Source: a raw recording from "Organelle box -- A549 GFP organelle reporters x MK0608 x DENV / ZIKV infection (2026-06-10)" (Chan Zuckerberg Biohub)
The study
Live A549 human lung adenocarcinoma cells carrying one GFP organelle marker and one mCherry virus reporter are filmed with or without dengue or Zika virus, and with MK-0608 (an inhibitor of viral genome replication) or its solvent DMSO.

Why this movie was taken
It is one of 16 fields of the Zika-infected, DMSO (vehicle) condition, well C4; the collection compares it with infected cells given MK-0608 and with uninfected cells given either treatment. Top left: GFP-SEC61B, marking endoplasmic reticulum. Top right: label-free phase, one plane. Bottom left: mCherry pAL17, a ZIKV translocation sensor; from general knowledge, not the record, such sensors are anchored in the ER and enter the nucleus once cut by the viral protease. Bottom right: merge, GFP green, mCherry magenta. Four frames, at 0, 6, 12 and 18 h after the first; filming began a few hours after virus was added (exact delay and dose not given). Spinning-disk confocal, 0.352 µm per pixel. GFP is a maximum projection that may not span the whole cell depth. Gamma is 0.7, contrast is fixed and bright parts can saturate; bleaching, drift and focus are uncorrected. Cells can move, divide or detach unseen between frames. Fields of one well may overlap and are not independent replicates.

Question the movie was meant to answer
In Zika-exposed cells without the antiviral, do the distribution and brightness of the ER marker and virus sensor, and the cells' appearance, change over 18 h, and in which cells?

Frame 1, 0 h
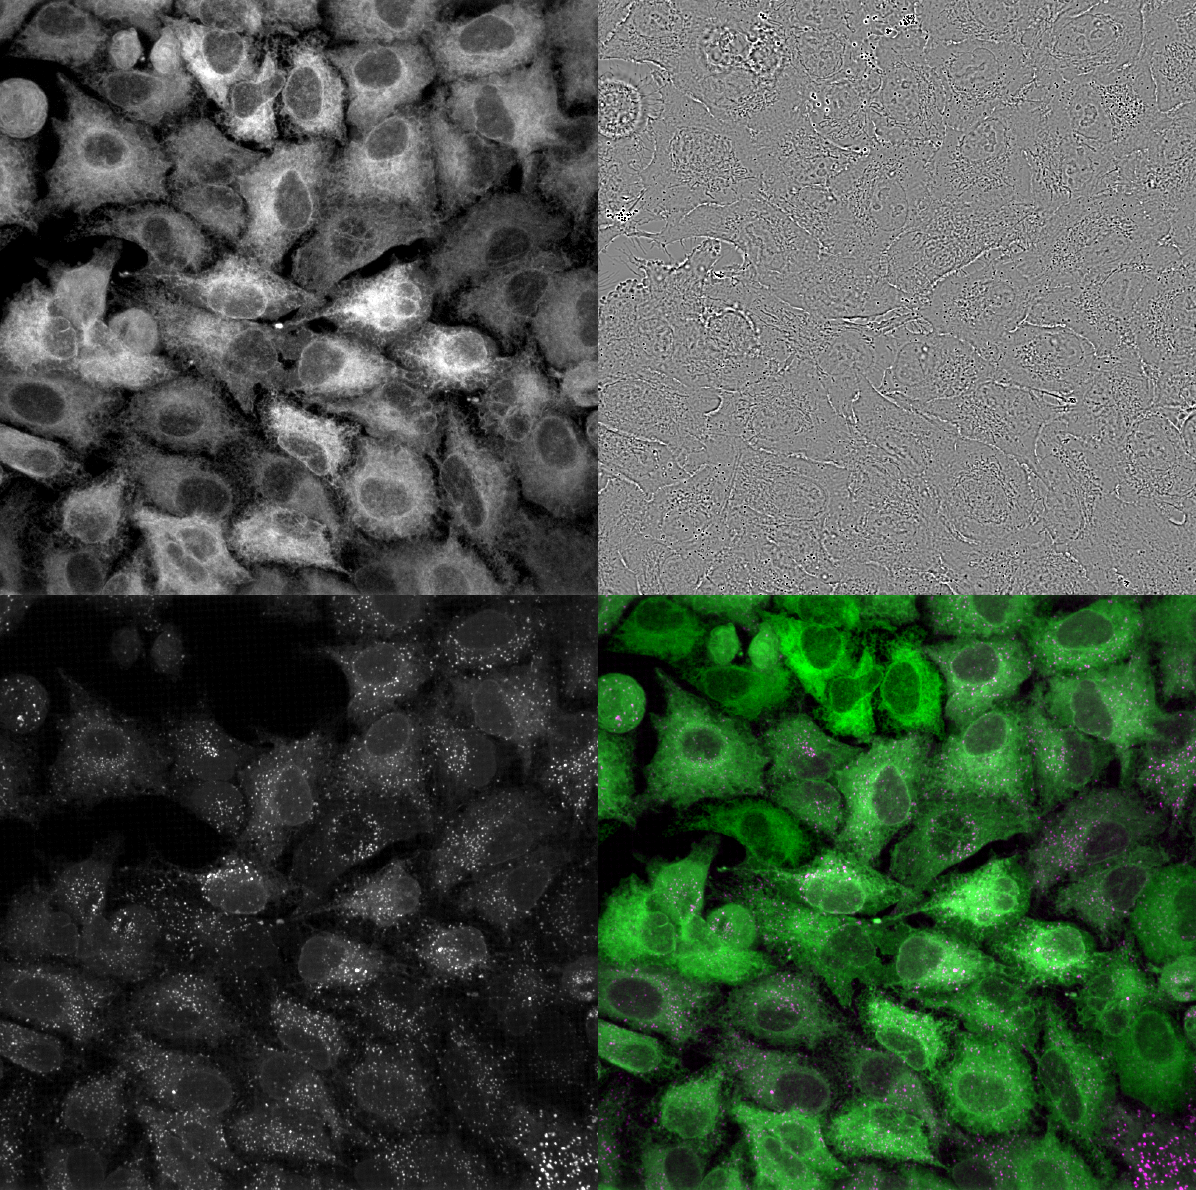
These A549 lung epithelial cells offer Zika virus the membrane it depends on, the endoplasmic reticulum. SEC61B belongs to the channel that feeds new proteins into the ER, so its GFP tag outlines that network and the continuous nuclear envelope. In other work, flaviviruses translate their polyprotein at the ER, cut it with the NS2B-NS3 protease and fold ER membrane into replication compartments, often gathered beside the nucleus. The sensor should report that protease by releasing mCherry into the nucleus. With only DMSO present, nothing blocks genome replication.

At this first time point, most cells look structurally intact: they form a nearly confluent, spread layer, with ER that is dense around the nucleus, lacy at the edges and rimming dark nuclei. SEC61B level varies between neighbours, probably from unequal expression. The sensor lies mostly in cytoplasmic puncta over a faint haze and nuclear rims; the puncta may be lysosomes or aggregates holding mCherry. No nucleus clearly stands out with sensor, so protease activity is not evident yet, though this cannot show which cells are infected. A group of SEC61B-bright cells has almost no sensor signal and could not report infection. A few rounded cells may be dividing or detaching, and several nuclei are already lobed or indented, so neither feature alone will indicate infection later.

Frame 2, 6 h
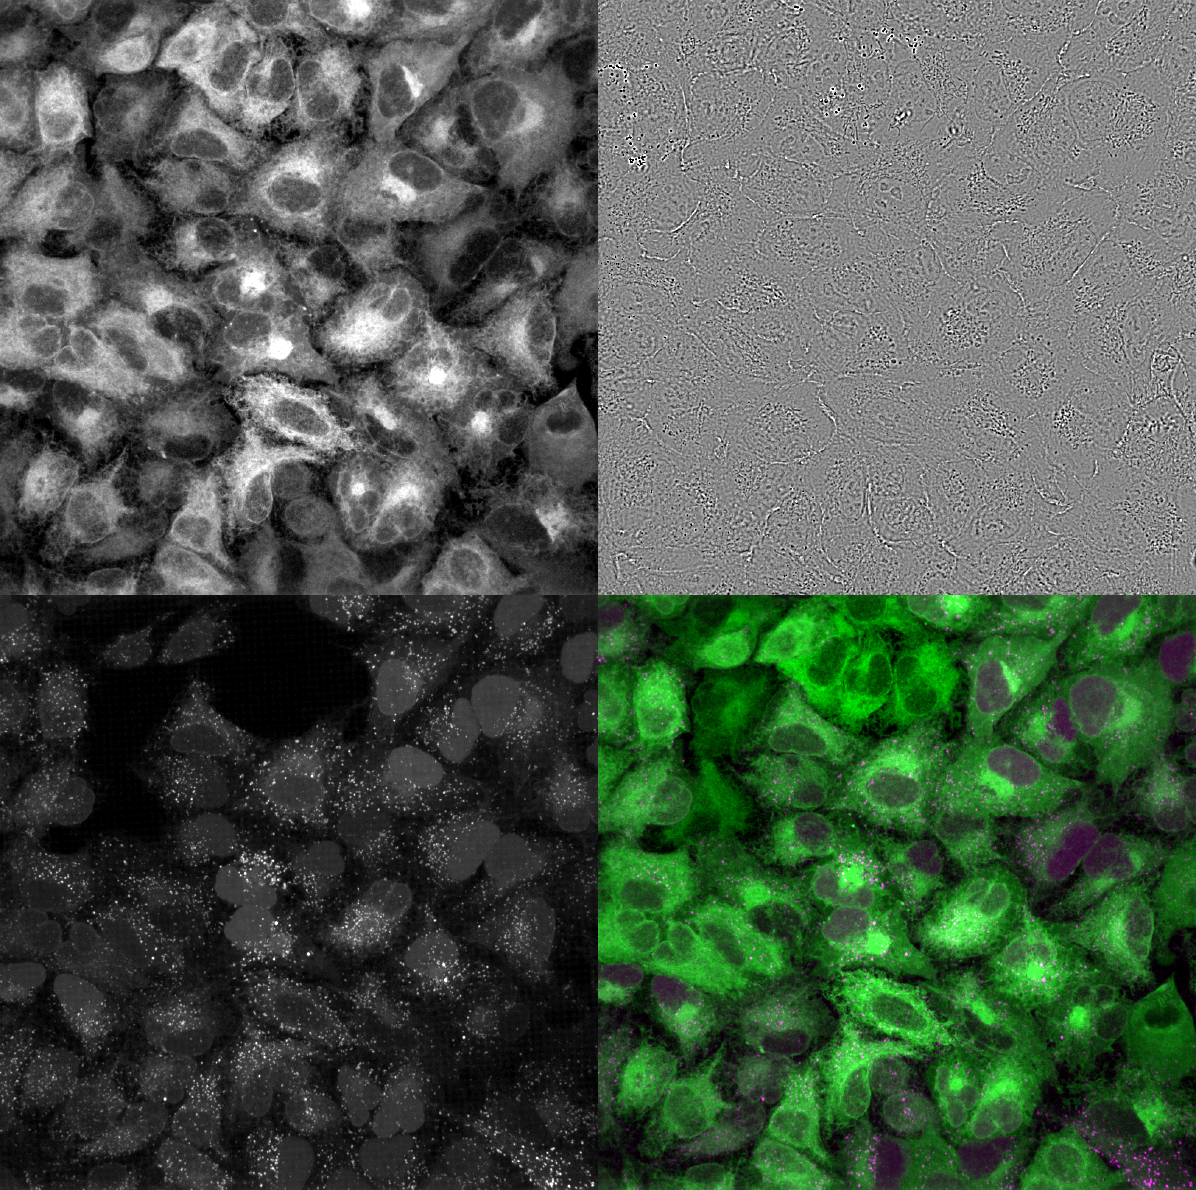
Zika's protease now appears to be at work in many cells, though its product is still sparse, and their ER is being reorganised. mCherry fills numerous nuclei, where none stood out at 0 h, as expected if NS2B-NS3 has cut the sensor from its ER anchor. Only a minority clearly outshine their own cytoplasm, so this looks like an early stage of cleavage; viral protein must already be made in those cells. In many of the same cells, SEC61B has gathered into a compact mass beside the nucleus, sometimes in a nuclear indentation, while a thinner network persists outside it. Zika is known to draw ER into perinuclear clusters rich in viral proteins and double-stranded RNA [PMC10754076]; the masses are probably these, although SEC61B does not mark viral RNA.

The response is uneven: some neighbours keep reticular ER and nuclei with little sensor, so they may be uninfected or at an earlier stage. A few nuclei fill with sensor where SEC61B is dim and no mass is obvious, so the two signs are not perfectly coupled. The sensor-poor, SEC61B-bright group keeps spread ER, but a dimmer sensor-poor neighbour has a faint focus beside its nucleus. Puncta persist, consistent with an mCherry pool the protease does not release. The layer remains attached and its small gaps have closed, and spread cells now lie where a rounded pair sat at 0 h, which suggests a recent division. Remodelling therefore precedes any widespread death.

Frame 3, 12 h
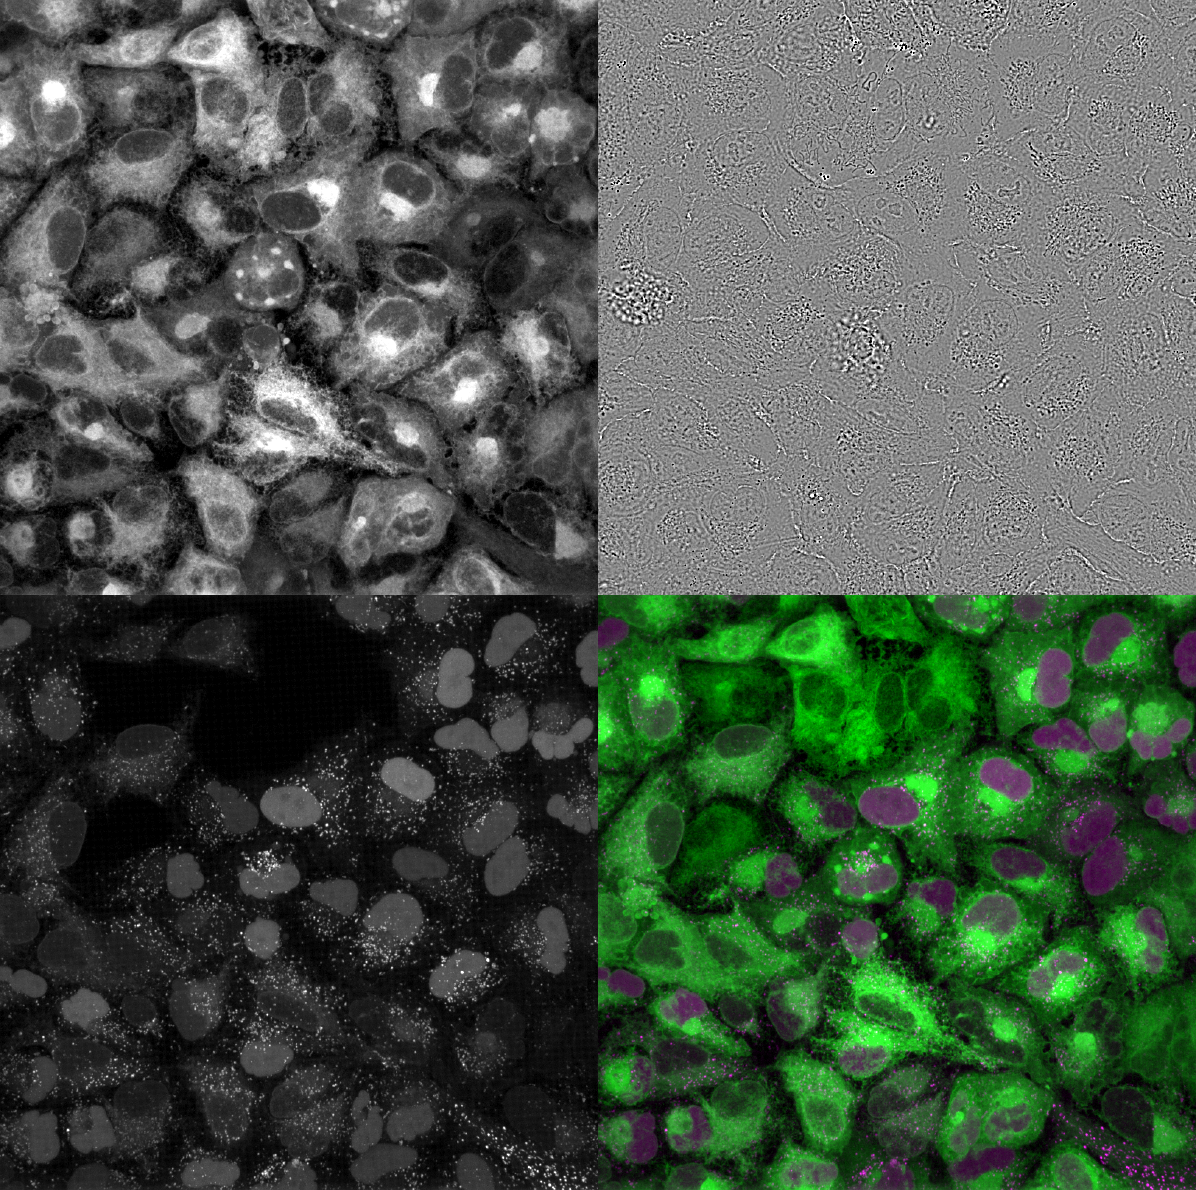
Zika's protease has now acted in most of the cells that can report it, the steepest rise so far: nuclei clearly brighter than their own cytoplasm go from a handful at 6 h to about 35. Many are also brighter, while the diffuse sensor outside nuclei fades, as expected if anchored sensor is being converted to nuclear mCherry. SEC61B has also condensed in more cells into dense juxtanuclear masses, and several nuclei are kidney-shaped around them, so the mass probably presses on the nucleus. Peripheral ER persists but is often dimmer than the mass, suggesting that membrane or SEC61B is redistributed toward it.

Damage is now visible in a few cells. Near the middle, where two cells had masses at 6 h, one cell has a small, round, sensor-filled nucleus, SEC61B-bearing blebs and a blistered phase texture, consistent with death. Its neighbour carries scattered SEC61B globules around a lobed, sensor-filled nucleus but is not blistered in phase, so its ER has changed form without evident death. A second blistered body is a shrunken cell or fragment with small blebs, sensor puncta and no clear nucleus, so not all damage can be tied to infection.

Some neighbours still keep reticular ER and sensor-poor nuclei. The sensor-negative group remains mostly spread, though the dim member's perinuclear focus is still there and somewhat clearer, possibly infection its missing sensor cannot report.

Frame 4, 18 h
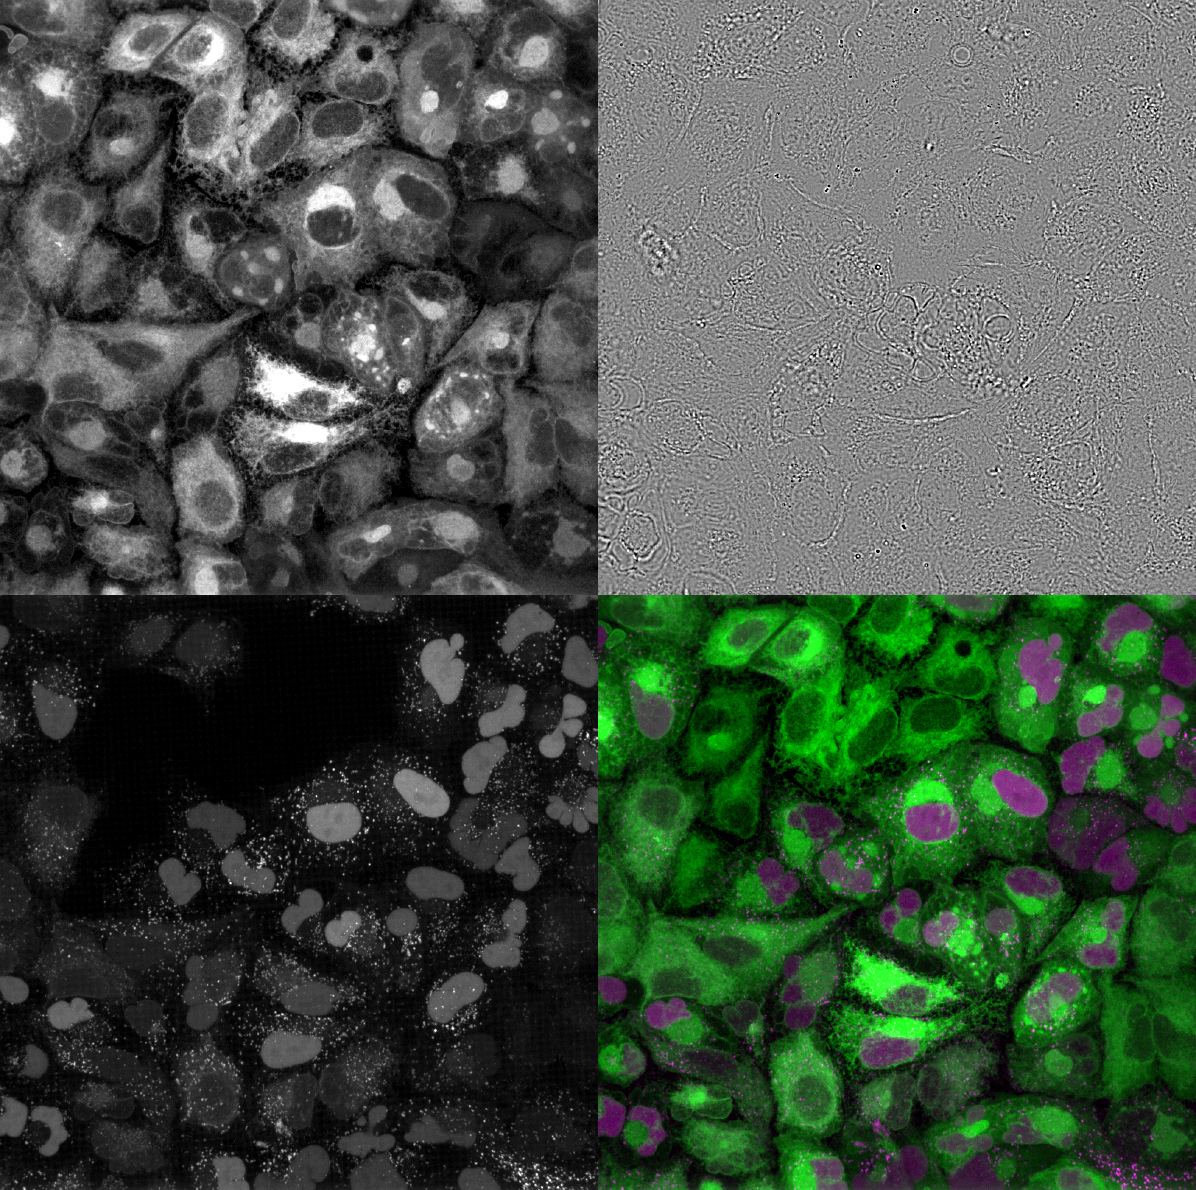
Zika's programme now deepens more than it spreads. About as many nuclei are clearly filled as at 12 h, roughly 35, but the brightest class has grown by half and diffuse sensor outside nuclei has fallen further. Recruitment has not stopped: in the very SEC61B-bright central pair, the upper cell, reticular with a sensor-poor nucleus at 12 h, now has a condensed ER mass and nearly three times the nuclear mCherry. Elsewhere masses persist or enlarge, one capping its nucleus, and more sensor-filled nuclei are deeply lobed, probably moulded by packed ER and altered cytoskeleton rather than necessarily apoptotic. Mean SEC61B across the layer is about 17% below its 6 h level, so the ER marker may be partly lost as well as moved.

The dim member of the sensor-negative group now has a distinct juxtanuclear mass, strengthening the case for infection its missing sensor cannot report. Its companions mostly keep spread ER, as do some sensor-bearing cells with dim nuclei.

ER globules now appear in more sensor-positive cells. A central cluster and another at the field's edge have ER drawn inward and large, smooth phase outlines; some outlines are nuclear lobes, but others hold no sensor and look like vacuoles. ER-derived vacuoles precede a paraptosis-like death in other Zika-infected cells [PMC6971992], which may be starting here. The small-nucleus cell that was blebbing is no longer recognisable at its place, so it probably died and detached. Its globule-bearing neighbour remains attached with a filled nucleus. Most of the layer survives.

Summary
Zika virus makes its proteins at the ER, where its protease also cuts the polyprotein. Here, SEC61B shows the ER's shape, and mCherry entering the nucleus is the expected report of protease activity. At 0 h, most cells had spread, reticular ER, no nucleus stood out with sensor, and sensor lay mainly in cytoplasmic puncta. By 6 h, sensor was entering many nuclei, mostly weakly, and ER had gathered beside the nucleus in many of the same cells. By 12 h came the steepest rise: clearly filled nuclei went from a handful to about 35, and dense ER masses were commoner, often in nuclear indentations. By 18 h their number had levelled off but many were brighter, one very SEC61B-bright cell had newly joined them, nuclei were more lobed, and ER globules and vacuole-like outlines appeared in more cells. Peripheral ER persisted, so much of the network was redistributed, though mean SEC61B fell about 17% from 6 to 18 h. A few cells looked damaged from 12 h and one blebbing cell disappeared, but most stayed attached. The masses are probably membrane drawn into or around replication regions, as in other Zika-infected cells [PMC10754076]; no viral RNA was imaged.

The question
Yes, all three change, but not in every cell. Many sensor-positive cells show both main changes, while some neighbours keep reticular ER and dim nuclei through 18 h. The sensor-poor group cannot report protease, though one member forms an ER mass. The comparison fields support attribution to infection. A second untreated infected field follows the same course (about 40 filled nuclei at 12 h, 49 at 18 h). One uninfected DMSO field and one uninfected MK-0608 field keep reticular ER, with no more than four filled nuclei at any time, and their mean SEC61B rises about 9%. In two infected MK-0608 fields the response is delayed rather than abolished: 4 and 6 filled nuclei at 12 h, 20 and 33 at 18 h, but only 3 and 4 in the brightest class against 16 and 24 without drug. This fits a dependence on genome replication. These are one well per condition, automated counts and unequal cell densities. Six-hour gaps make cell identities and the order of events uncertain, and damage is not confined to cells with clear nuclear sensor.

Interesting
1. Nuclei become kidney-shaped, then deeply lobed, around ER masses (6 to 18 h). The mass, or a cytoskeletal cage around it, may mould the nucleus. The association is fairly certain, the cause is not, since some nuclei were lobed at 0 h and in uninfected cells. Published work disagrees on the machinery: Zika's ER clusters moved without microtubules in one study [PMC10754076], while one-sided clustering of replication vesicles needed microtubules in A549 and neural progenitor work [PMC13288479]. Test: frequent imaging with lamin, tubulin and vimentin markers, with and without microtubule disruption.

2. A cell in the sensor-poor group develops a juxtanuclear ER mass (faint at 6 h, clearer at 12 h, distinct at 18 h). ER shape might reveal infection the sensor misses; a stress response or SEC61B overexpression could also explain it, and an uninfected cell carries a compact SEC61B spot throughout. Moderate confidence in the mass, low in its cause. Test: stain the same field for NS3 and double-stranded RNA.

3. A cell with scattered ER globules at 12 h still seems attached at 18 h, with a sensor-filled nucleus, whereas its blebbing neighbour is gone. Globules may be a tolerated ER state, such as whorls or aggregates, rather than death. Low to moderate confidence, because identity is inferred. Test: correlative electron microscopy, photobleaching recovery of SEC61B, and a live caspase reporter.

